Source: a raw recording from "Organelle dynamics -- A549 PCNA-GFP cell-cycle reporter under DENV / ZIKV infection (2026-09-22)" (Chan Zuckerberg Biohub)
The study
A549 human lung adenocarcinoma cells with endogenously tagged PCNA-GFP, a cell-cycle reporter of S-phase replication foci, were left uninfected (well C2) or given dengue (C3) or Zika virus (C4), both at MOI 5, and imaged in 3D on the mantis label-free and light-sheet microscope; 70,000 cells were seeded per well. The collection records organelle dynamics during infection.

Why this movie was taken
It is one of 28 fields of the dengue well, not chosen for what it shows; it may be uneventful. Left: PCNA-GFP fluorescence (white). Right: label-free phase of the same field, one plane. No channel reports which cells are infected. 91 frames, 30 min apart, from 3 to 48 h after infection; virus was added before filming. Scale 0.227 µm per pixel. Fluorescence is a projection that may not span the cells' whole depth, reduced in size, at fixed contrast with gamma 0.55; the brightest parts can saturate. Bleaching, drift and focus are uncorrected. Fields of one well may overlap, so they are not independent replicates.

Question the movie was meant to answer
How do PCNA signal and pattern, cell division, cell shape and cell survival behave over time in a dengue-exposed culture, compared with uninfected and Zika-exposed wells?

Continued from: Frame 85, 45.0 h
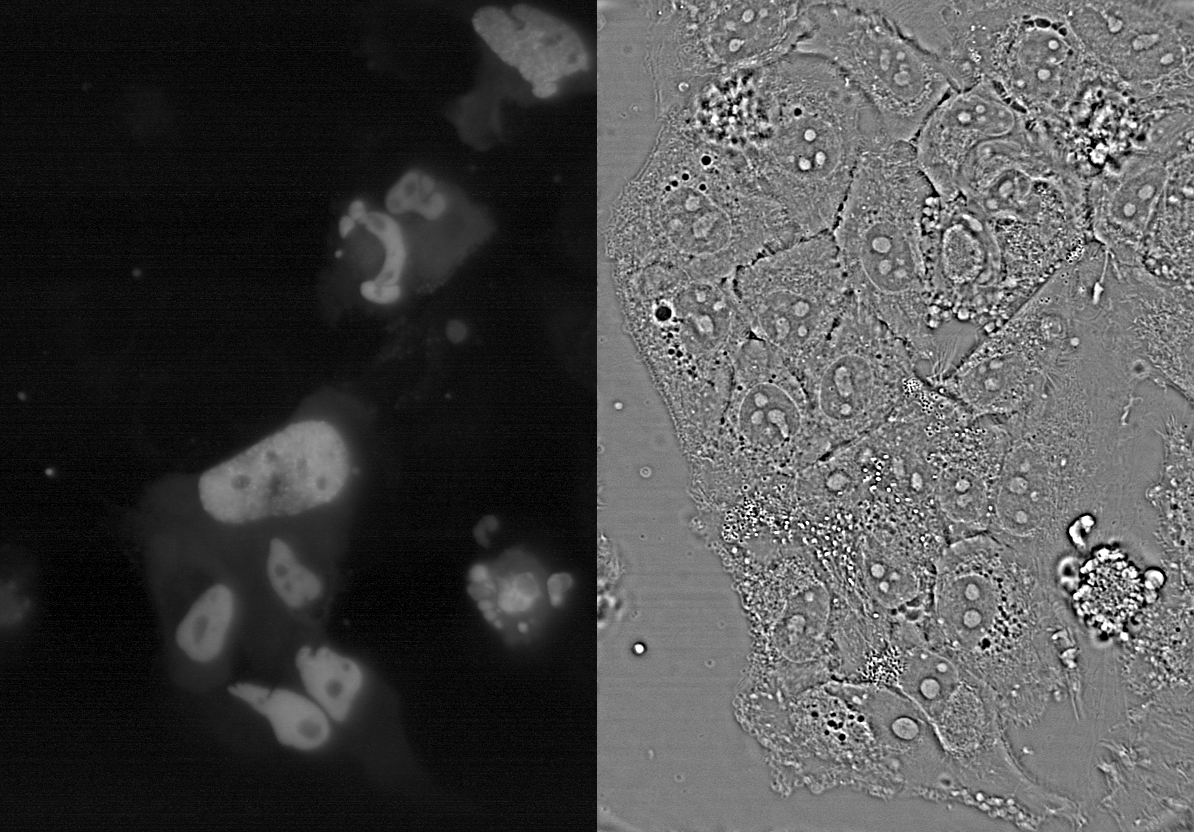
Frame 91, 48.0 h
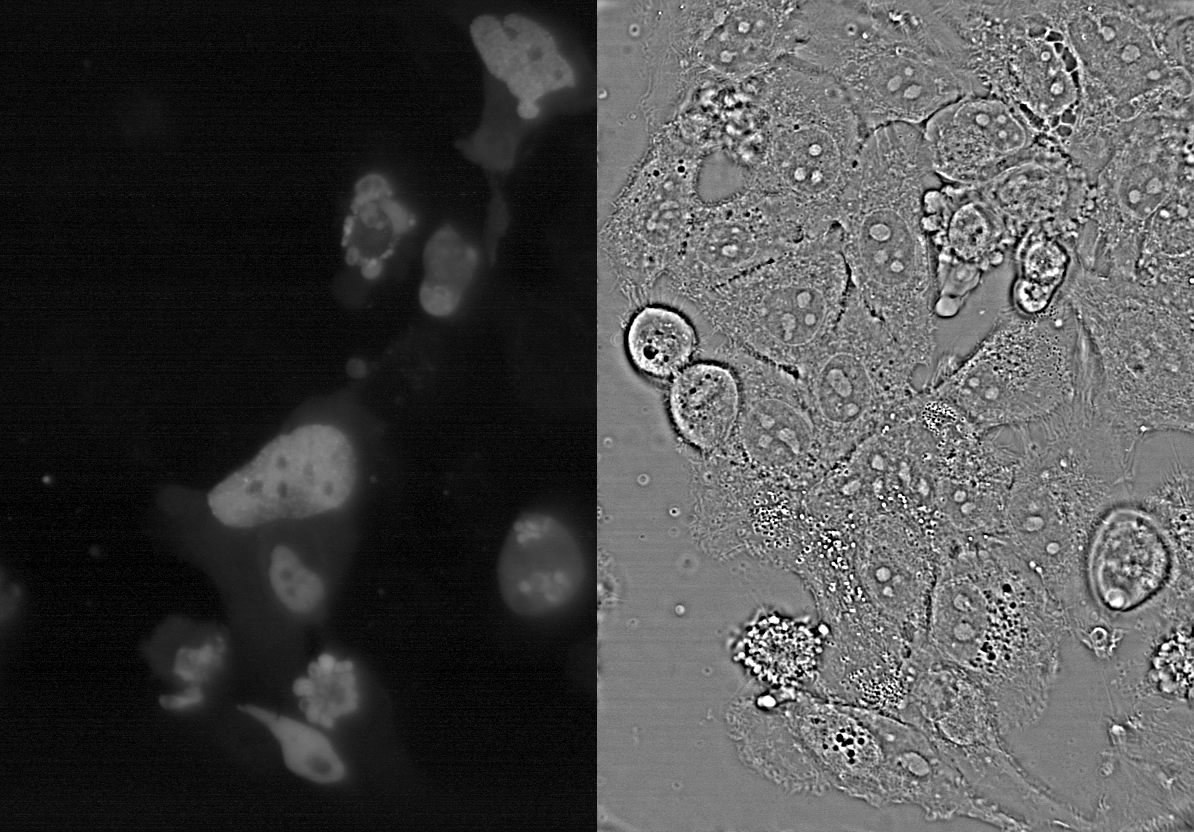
Apoptosis spreads through the tagged cells. Both upper daughters die about 25 h after birth: one contracts and blebs from 45.5 h and ends as a compact two-lobed body, while the crescent-nucleus cell pulls in from 46.5 h, its PCNA breaking into clumps around the persistent PCNA-poor compartment. One older G1 daughter stays spread until 46.5 h, retracts on fibres at 47.0 h and is a blebbing mass by 48.0 h. Its neighbour's nucleus splits into a rosette of lobes from 46.0 h while its cell remains flat, probably from envelope damage or early death. The other two older daughters remain intact and focus-free, and the central nucleus survives.

The large cell's dead daughter rounds into a smooth oval still holding PCNA-GFP, perhaps early secondary necrosis without full rupture.

Untagged edge cells still divide, at 46.5 and 48.0 h. Deaths in separate lineages weaken my inherited-damage idea. Late infection fits. GFP phototoxicity or tag-related stress alone fits less well, since tagged cells in two uninfected fields, imaged the same way, keep replicating and dividing to the end with no comparable deaths noticed; lobed nuclei do occur there, so they are not specific.

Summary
PCNA clamps DNA polymerase to its template, so its pattern reports replication. From 3 to 21 h, tagged A549 cells kept cycling. S-phase foci coarsened into late clumps (11.0 h in the pair, 17.5 h in the upper cell), then cleared as nuclei entered G2 for about 2-3 h. At mitosis, envelope breakdown released PCNA through the cell. Four tagged cells divided between 14 and 21.5 h, their eight daughters respreading with nuclei low in PCNA and without foci. None visibly re-entered S phase. One large central nucleus lost its S-phase pattern after 13.5 h, was as even as a G2 nucleus by about 20-23 h, and never divided.

Untagged cells kept migrating and dividing, filling gaps until 48 h. Vacuoles, present from 3 h, became prominent around 33-39 h, then partly cleared. One tagged daughter died by apoptosis at about 28 h; from 43 h deaths clustered, leaving five of eight tagged daughters dead and a sixth with a fragmenting nucleus. Untagged cells also died, apparently including a vacuolated one. Dengue replicates in the cytoplasm, so it could affect these events only indirectly; in other work dengue triggers an unfolded protein response in A549 cells (PMC2045667).

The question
Partly. The movie describes the dengue-exposed culture well: ordered S-phase patterns and mitoses early (3.0, 8.5 and 17.5 h), focus-free daughters with the first apoptosis (28.0 h), and late blebbing and lobed nuclei alongside a fresh division (48.0 h). Exposure therefore did not stop division across the culture or kill it within 48 h. Sampled frames of other fields give a limited comparison. In two uninfected fields, tagged daughters re-entered S phase, often within 8-13 h, and tagged cells still divided late, without comparable tagged-cell deaths. In two more dengue fields a few daughters re-entered S phase, none was seen to divide again, and deaths accumulated. In one Zika field a daughter replicated and divided before many cells died. Vacuole clusters and lobed nuclei also occur uninfected. The contrast favours a late effect of exposure over phototoxicity alone, but it rests on one well per condition, few related cells and no infection marker, so cause is not shown.

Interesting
1. Tagged daughters stopped cycling. All eight stayed focus-free until death or the end, up to about 32 h, while untagged neighbours divided. This suggests prolonged G1 or quiescence, perhaps from p21 induced by DNA damage. Uninfected daughters mostly re-entered S phase, although one stayed focus-free for about 25 h. I am fairly confident of the pattern, not the cause. EdU, p21 and dengue NS1 staining across wells would test it.

2. Slow nuclear return of PCNA preceded death, but is probably not its cause. All four daughters with delayed enrichment died, against one, and perhaps a second, of four that recovered faster. However, the large cell's longer-lived daughter had strongly enriched PCNA hours before dying, and slowly recovering uninfected daughters went on to replicate. The four come from just two mothers, so confidence is low. An NLS reporter, lamin imaging and lineage tracking in all wells would test it.

3. The large central nucleus finished an S-like pattern but did not divide for more than 25 h. Peak granularity followed by an even signal marks the S-to-G2 step in other PCNA-reporter cells (PMC5464964), so this looks like a G2 hold or exit without mitosis; a lobed nucleus at the field's margin behaved alike. An uninfected giant nucleus, by contrast, lost its foci and divided within about 5 h. Loss of the S pattern is clear, the cause is not. DNA content, cyclin B1 and γH2AX would separate G2 arrest from polyploid G1.

